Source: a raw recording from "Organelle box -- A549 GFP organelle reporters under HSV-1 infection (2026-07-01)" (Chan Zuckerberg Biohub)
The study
Live A549 human lung adenocarcinoma cells, each well carrying one GFP-tagged organelle marker, are left uninfected or infected with mCherry-tagged herpes simplex virus 1 (HSV-1) at MOI 3 and imaged by spinning-disk confocal every 3 h.

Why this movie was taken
It is one of 16 infected fields (well B6) for the CLTA marker; 9 uninfected fields (well A6) are the control. The collection pairs organelle reporters with label-free phase, virus and DNA signals; nobody chose this field for what it shows. Top left: GFP-CLTA, marking clathrin-coated vesicles (maximum projection, which may not span the whole cell depth). Top right: phase reconstructed from brightfield, one plane. Bottom left: virus mCherry, which fills infected cells, one plane. Bottom right: Hoechst (DNA), one plane. Seven frames, at 0, 3, 6, 9, 12, 15 and 18 h after virus was added; 0.351 µm per pixel. Cells can move, divide or detach unseen between frames. Fluorescence is shown at fixed contrast with gamma 0.7; the brightest parts can saturate. Bleaching, drift and focus are uncorrected. Fields of one well may overlap and are not independent replicates.

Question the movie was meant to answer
Do the CLTA signal, cell shape, virus mCherry and DNA stain change over 18 h after virus is added, and if so when and in which cells?

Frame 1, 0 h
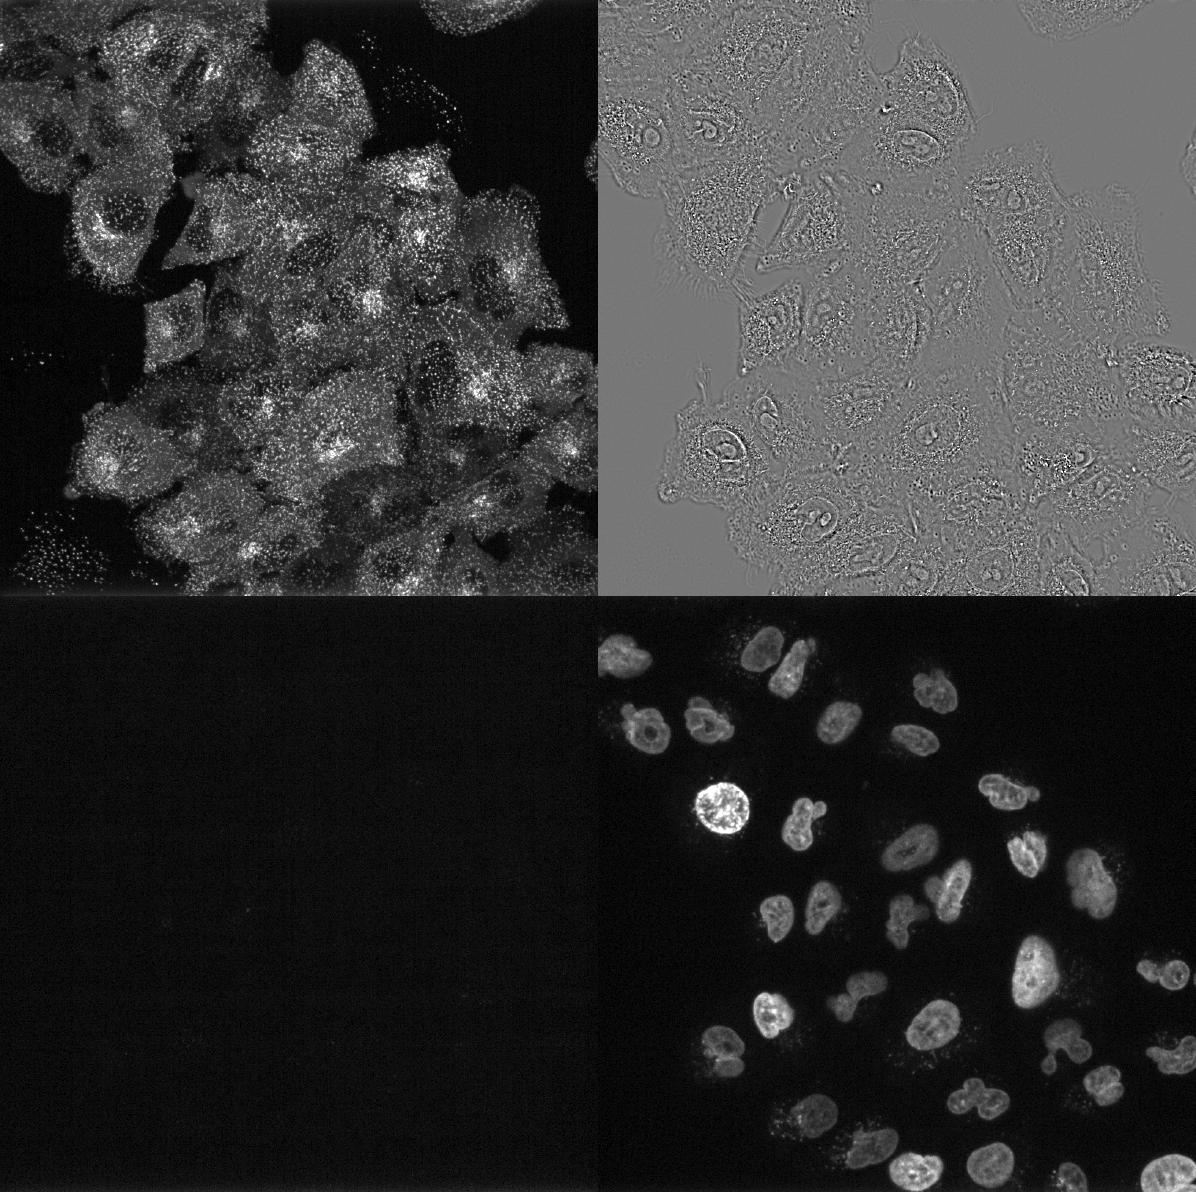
These A549 lung carcinoma cells carry GFP on clathrin light chain A, part of the coat that bends membrane into vesicles. At the plasma membrane clathrin drives endocytosis; at the trans-Golgi network and endosomes it sorts cargo such as lysosomal enzymes. Both pools appear to be present: scattered puncta, probably coated pits and vesicles, cover the cells, and a dense cluster beside many nuclei probably marks the Golgi and endosome region. The diffuse haze probably includes unassembled clathrin, and its level varies between cells.

HSV-1 delivers its genome to the nucleus, replicates there and, in other work, reorganises chromatin and the Golgi and endosomal membranes used for its final envelopment. The experiment asks whether clathrin, cell shape and DNA change as mCherry reports viral gene expression.

No cell yet shows mCherry above background, as expected before viral proteins accumulate; virus may already be binding. The cells are flat and spread in a cohesive island with free edges. Many nuclei are already lobed or budded, so such shapes cannot later be blamed on infection alone. One round nucleus at the island's edge has bright, clumped chromatin, probably a cell entering mitosis. Faint Hoechst specks outside some nuclei may be mitochondrial DNA or dye in lysosomes.

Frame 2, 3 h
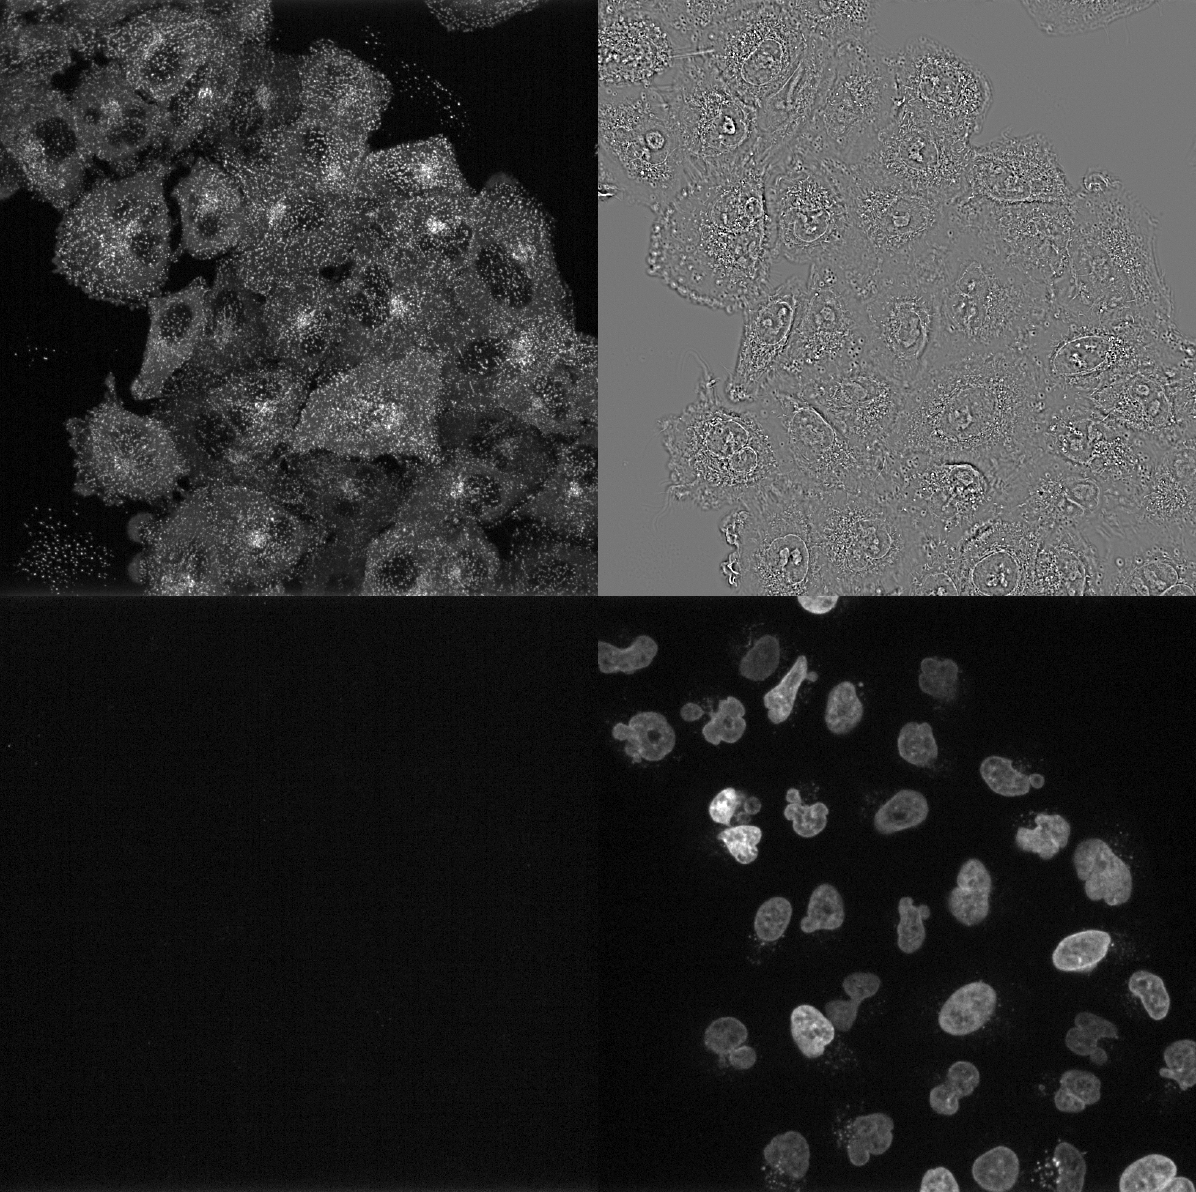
The cell suspected of entering mitosis has separated its chromatin: where one bright, clumped nucleus sat at the island's edge there are now two bright, irregular nuclei with a small, fainter DNA body beside them. This supports the earlier reading. Both nuclei appear to lie within one cell outline, so cytokinesis may be unfinished or have failed, and the small body may be a micronucleus. This cell's dense clathrin cluster has given way to scattered puncta, as expected if the Golgi, which disperses in mitosis, has not yet reassembled.

No cell shows mCherry above background. Other work puts HSV-1 genomes in the nucleus and early genes active by about this time, but detectable mCherry also needs accumulation and fluorophore maturation, so infection is not excluded.

Most other cells stay spread and keep puncta and a juxtanuclear clathrin cluster. One edge cell has pulled in, with a spiky margin and a weaker cluster; ordinary motility could explain that. Nuclear lobes shift without a consistent trend.

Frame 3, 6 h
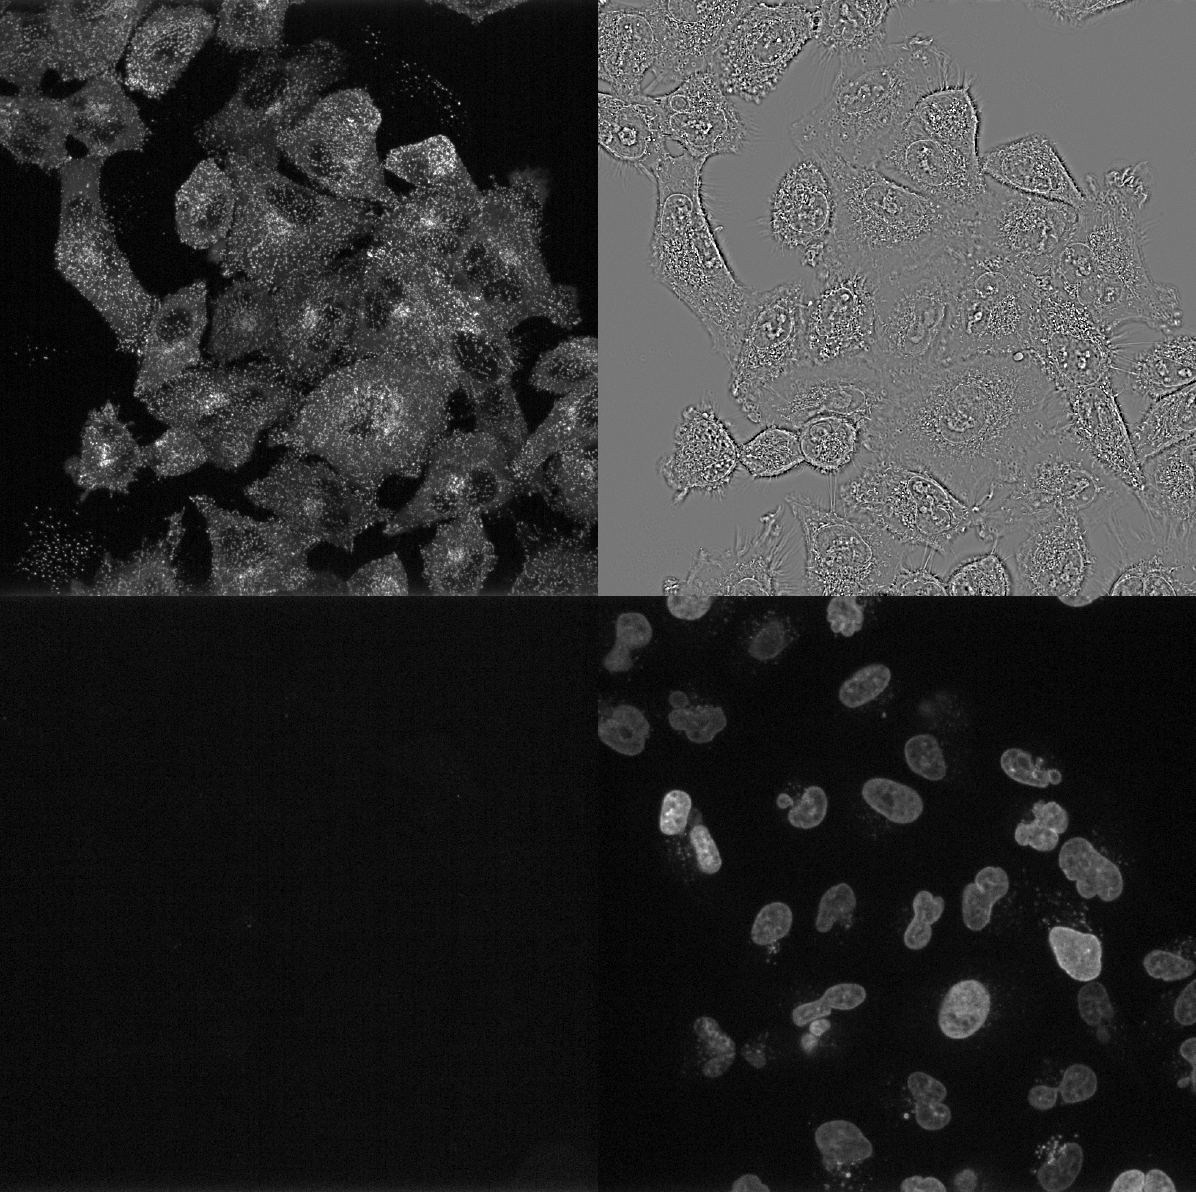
The island is losing cohesion: many cells have pulled in their margins, opening gaps, while thin fibres still tether them to the substrate. Retraction fibres like these form when a cell contracts faster than it releases its adhesions. Cells cover about 71% of the field, down from 80% at 3 h, whereas in three uninfected fields cover rises over the same interval. Early HSV-1 cytopathic effect, which in other work includes cytoskeletal changes, is therefore a better explanation than motility or imaging stress, although the uninfected cells are in another well.

Viral expression is just starting. The large cell at the field's border has a weak but clear mCherry signal, and the triangular edge cell and a small rounded cell lower in the island have a trace. Most retracting cells still have none, so contraction is running ahead of detectable mCherry.

Clathrin puncta persist, but the juxtanuclear cluster looks looser or weaker in several cells. Golgi or endosomal dispersal could explain this, as could the changed cell shape.

The cell that divided its chromatin now has two smooth, less condensed nuclei with the faint body still between them, apparently in one elongated outline. This favours failed cytokinesis. Small bright DNA bodies lie where a large nucleus sat, in or beside the small rounded cell; its mCherry trace makes death less likely. Other nuclei show no shared change.

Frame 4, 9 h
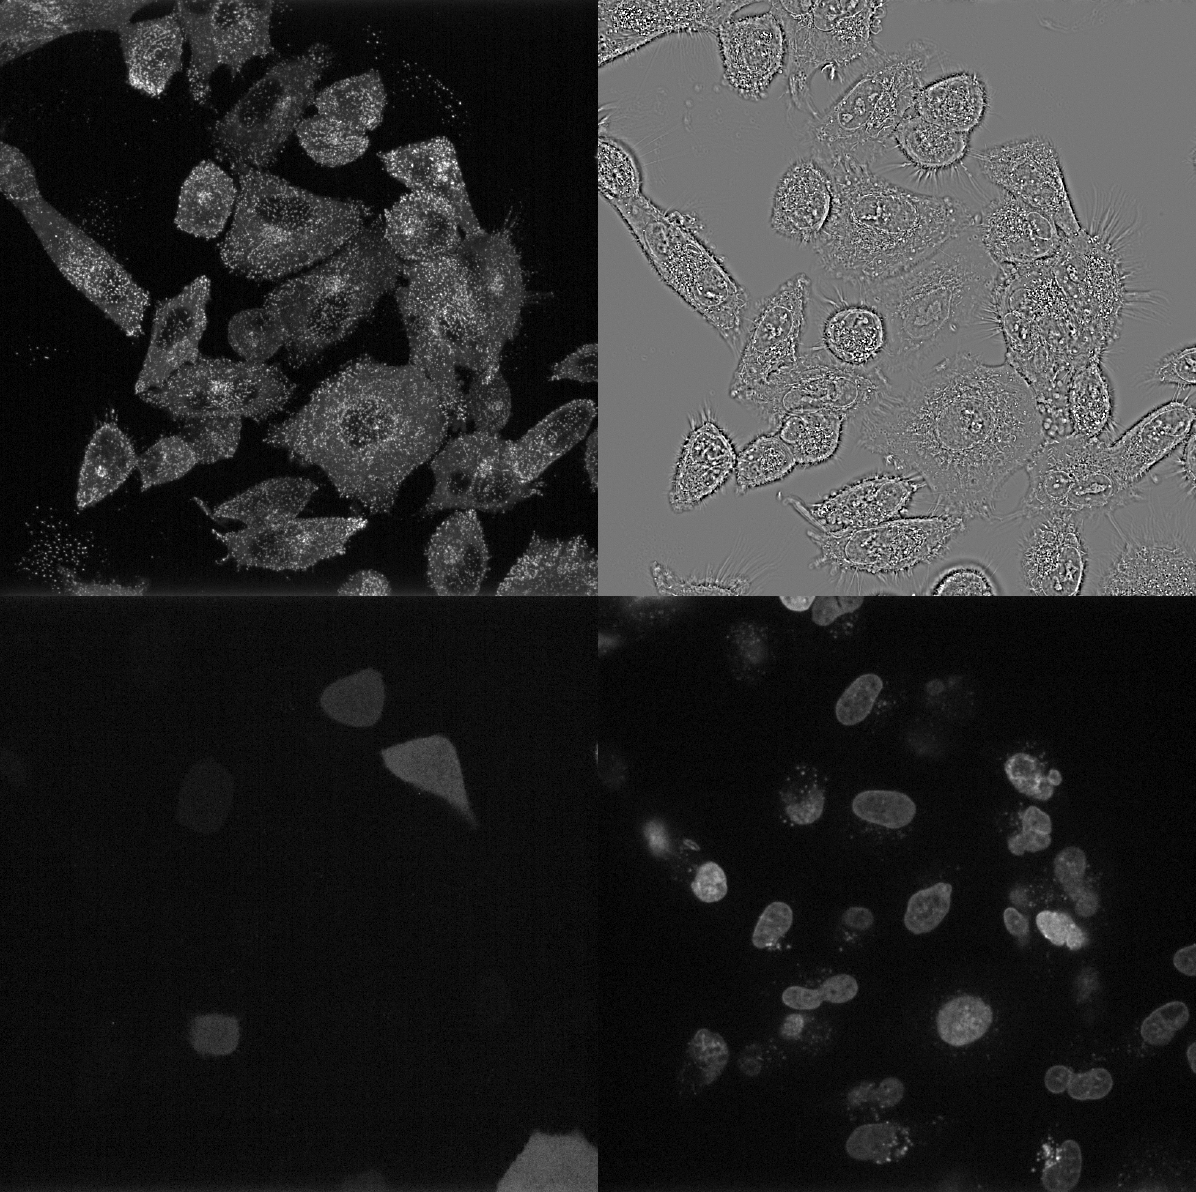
Viral gene expression, only a trace before, has become obvious. mCherry above background has risen more than tenfold in the triangular edge cell and the large cell at the field's border. It also fills one of two abutting rounded cells above the triangular cell and a small contracted cell lower in the island, with fainter signal in a few others. About an eighth of the cell area is clearly positive. Cells probably differ in how many genomes entered and how soon they became active; in other work HSV-1 reporter onset varied by more than 3 h between cells even at MOI 5 (PMC5671993). mCherry-negative cells may therefore still be infected.

Contraction has spread, widening the gaps and exposing retraction fibres; cells now cover about 57% of the field, while uninfected fields continue to fill in. It affects positive and negative cells alike, so mCherry does not predict shape cell by cell. One cell with essentially no mCherry has rounded up with few clathrin puncta and no evident mitotic chromosomes.

The perinuclear clathrin cluster has loosened in the largest cell, which lacks mCherry and remains spread, but persists elsewhere. The small positive cell appears to be the one with compact DNA bodies at 6 h; its rising expression makes death by then unlikely. The binucleate cell still looks undivided. No DNA change yet distinguishes positive cells.

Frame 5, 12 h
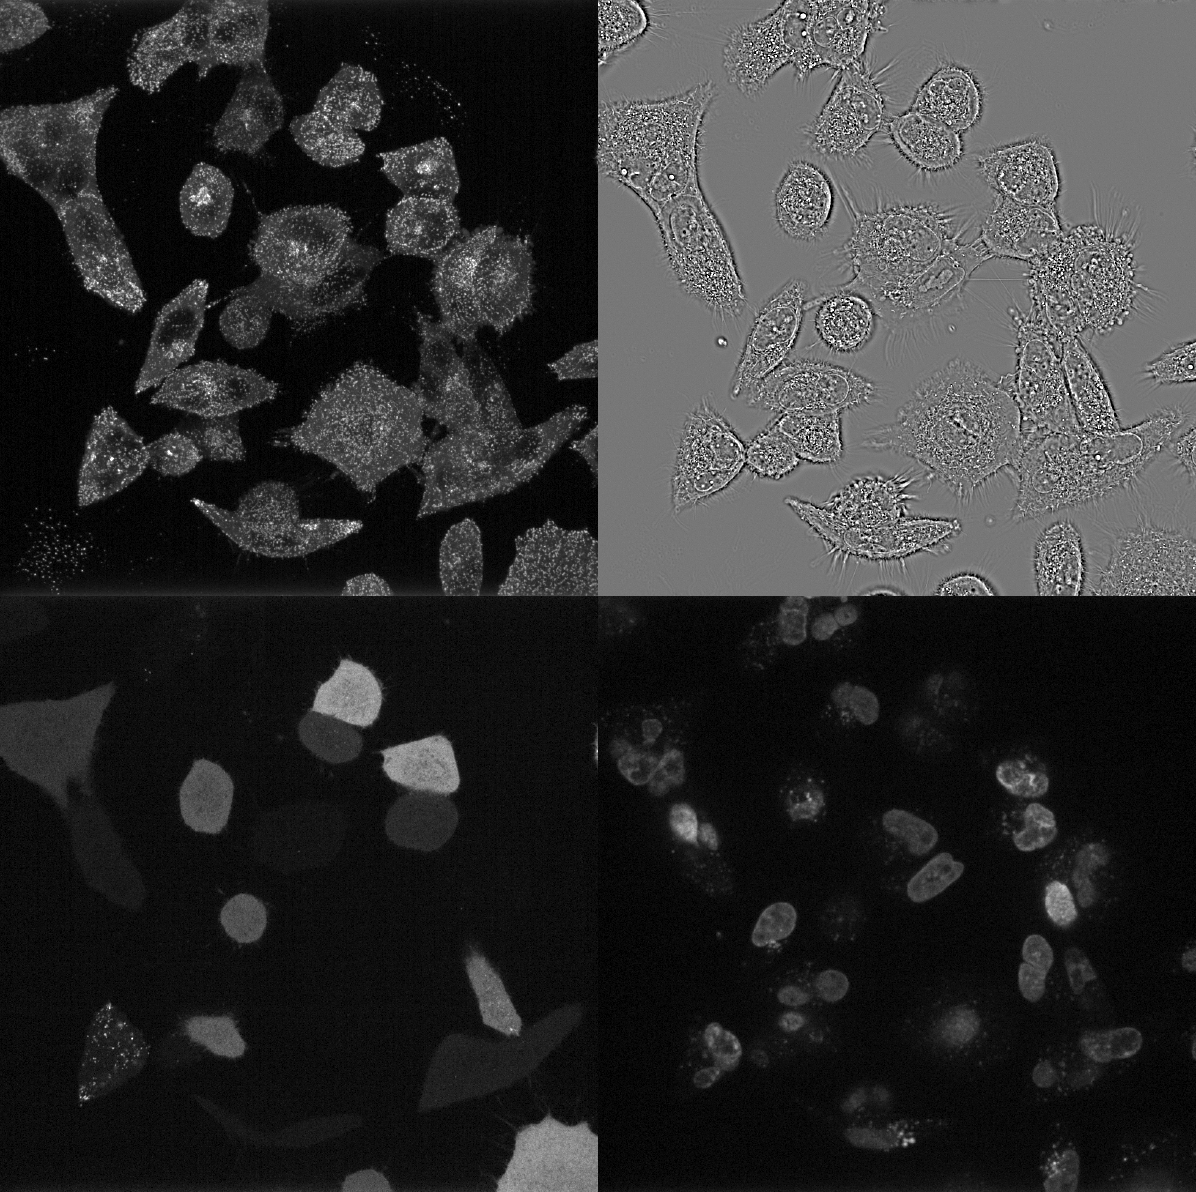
Viral gene expression has risen sharply and spread to more cells. The triangular edge cell, the upper rounded cell and the large border cell have brightened strongly. Cells negative or barely positive at 9 h now contain mCherry, including the upper cell's partner, a narrow cell in the lower island and the cell that had already rounded up. The 9 h "negative" group therefore included infected cells, and contraction can precede detectable mCherry.

Retraction continues: the central spread cells have drawn in, leaving radiating fibres, and the largest cell has shrunk. Its clathrin puncta now also lie over the nucleus, probably because it thickened. Yet a moderately positive cell at the left edge stays spread, so expression and shape remain loosely coupled. The triangular and oval positive cells keep a compact juxtanuclear clathrin cluster, so strong expression does not require its loss.

The triangular cell's chromatin looks patchier, with bright rims around darker areas. Viral replication compartments could cause that, but its nucleus was already irregular. One lower-left cell carries mCherry specks, perhaps viral assemblies or endocytosed debris.

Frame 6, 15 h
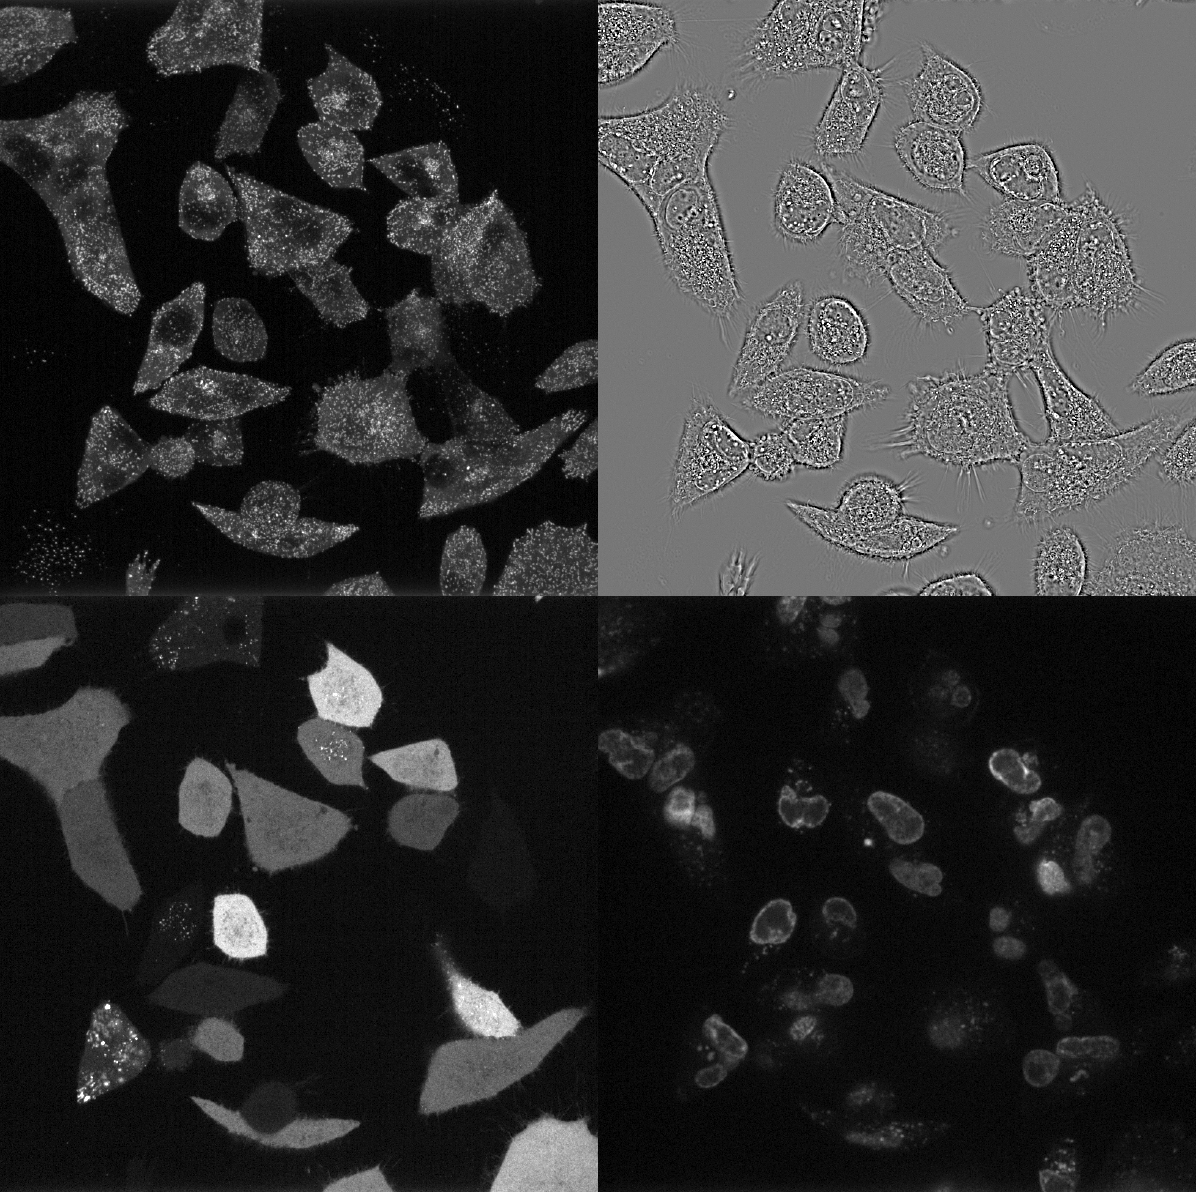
Viral gene expression has spread to most cells and is accelerating in some. The cell that rounded up early and the narrow lower cell are now among the brightest for mCherry, and the barely positive central cell has brightened about twentyfold, while the triangular cell is near a plateau. The large spiky cell still lacks clear mCherry despite contracting.

Nuclear remodelling is now more convincing. Chromatin forms bright rims around darker interiors in the triangular, oval, central and rounded cells and in the weakly positive spindle-shaped neighbour. In the spindle cell, whose nucleus looked full at 12 h, the rim is now almost twice as bright as the core; uninfected nuclei stay nearly even. Viral replication compartments pushing host chromatin outward, as reported in other infected cells (PMC6832731), would explain this. Single-plane focus may add to it but would affect uninfected nuclei too.

mCherry puncta differ between cells. In the spindle cell they overlie the nucleus, possibly viral assemblies; in the upper rounded cell's partner they gather at the cell centre, overlapping its clathrin cluster; in the lower-left and top cells they scatter through cytoplasm, where endocytosed virus or debris is equally plausible.

The triangular and oval cells keep juxtanuclear clathrin clusters; these have dimmed, but so has the rest of each cell's GFP, so the clusters have not clearly dispersed. Puncta persist in most cells. The central cell has become angular, so shape change is not simply progressive rounding.

